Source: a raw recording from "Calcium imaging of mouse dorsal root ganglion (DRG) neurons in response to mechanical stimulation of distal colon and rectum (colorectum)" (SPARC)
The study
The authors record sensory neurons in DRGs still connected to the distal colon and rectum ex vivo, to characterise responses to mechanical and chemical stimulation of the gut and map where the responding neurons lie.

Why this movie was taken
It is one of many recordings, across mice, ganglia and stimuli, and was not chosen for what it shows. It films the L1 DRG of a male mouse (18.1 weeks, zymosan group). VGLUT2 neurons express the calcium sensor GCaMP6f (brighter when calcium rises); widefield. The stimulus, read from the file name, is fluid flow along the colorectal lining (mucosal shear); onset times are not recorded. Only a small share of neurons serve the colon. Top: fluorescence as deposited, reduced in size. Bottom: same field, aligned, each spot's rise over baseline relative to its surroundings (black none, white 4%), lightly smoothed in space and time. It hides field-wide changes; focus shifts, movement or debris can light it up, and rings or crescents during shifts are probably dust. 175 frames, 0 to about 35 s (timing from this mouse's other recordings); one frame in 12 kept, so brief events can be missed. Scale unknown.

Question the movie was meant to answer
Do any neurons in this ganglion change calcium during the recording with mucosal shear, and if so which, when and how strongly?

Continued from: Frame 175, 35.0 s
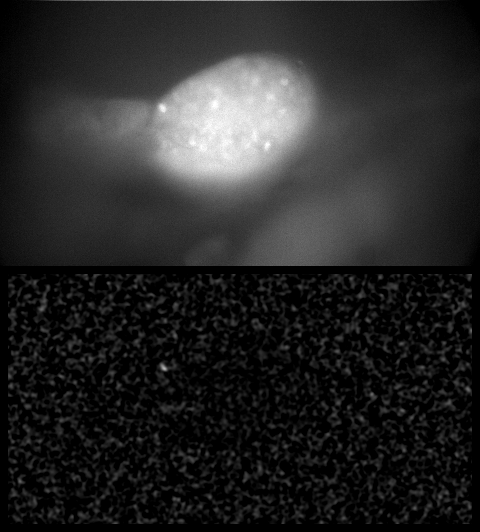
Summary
In this L1 ganglion, each sensory soma reports firing indirectly: spikes open voltage-gated calcium channels, GCaMP6f brightens, then calcium is cleared. One neuron at the nerve-joined end dominates. Its fluorescence climbed from about 7% above rest at 0 s to 11-12% at 0.8 s, held near 8-10% until 3 s, then fell, halving in little more than a second and reaching the flicker between 6 and 7 s. This fits a train of spikes followed by clearance. The same cell made small rises of about 1% near 19.6 s and 0.8% near 23.2 s. A mid-ganglion neuron peaked at about 1.5% at 4.0 s, and another cell held about 1% from 14.7 to 15.7 s. A weak patch beside a bright soma appeared twice, at 1.2-2.2 s and near 9.9 s.

From about 31 s a second neuron at the nerve-joined end, about a soma-width from the first and touching a bright soma, brightened, stepping up at 33.8 s and holding to the end.

The ganglion itself trembled slightly from about 5.4 to 26.6 s. The same mouse's other two L1 shear recordings tremble over nearly the same period, so this probably marks the flow.

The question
Yes, a few neurons change calcium, but none clearly with shear. If the tremor marks flow, the strongest signal (first neuron, 11-12%) and the mid-ganglion rise came before it, and the second strongest (about 3.5% in the display, 6% in the unprocessed fluorescence, at 34.3 s) began about four seconds after it. During it there were only weak events of about 1%: the first neuron near 19.6 and 23.2 s, and two other sites near 9.9 and 15 s. They were scattered in time and none followed the onset. The late signal is probably a neuron, since the tissue was still and the bright soma beside it did not dim, but local movement is not excluded. Flow timing is inferred, and weak, brief or deep responders could be missed.

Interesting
1. The most active neuron is not visible as a bright soma at rest. Resting brightness may reflect sensor level, depth or cell health rather than excitability. I am confident of the observation here but not of the generalisation; comparing resting brightness with responses across recordings, with a depolarising stimulus at the end, would test it.

2. Its recovery took over three seconds, against the usual 1-2 s for GCaMP6f in DRG somata (PMC6513768). A large calcium load after a spike train, or a few late spikes (there is a small lift at 4.4 s), could explain this; I am moderately sure it is slow, but not why. Electrically evoked trains of known length would separate them.

3. The clearest activity falls outside the probable flow. Other focal layers of this ganglion also show neurons active before 5 s, so spontaneous firing is the simplest reading, perhaps in neurons that do not serve the colon. Mucosal afferents are usually silent at rest (PMC6288476), which fits. My confidence is moderate; a recorded valve signal, repeated shear and retrograde labelling of colonic neurons would test it.

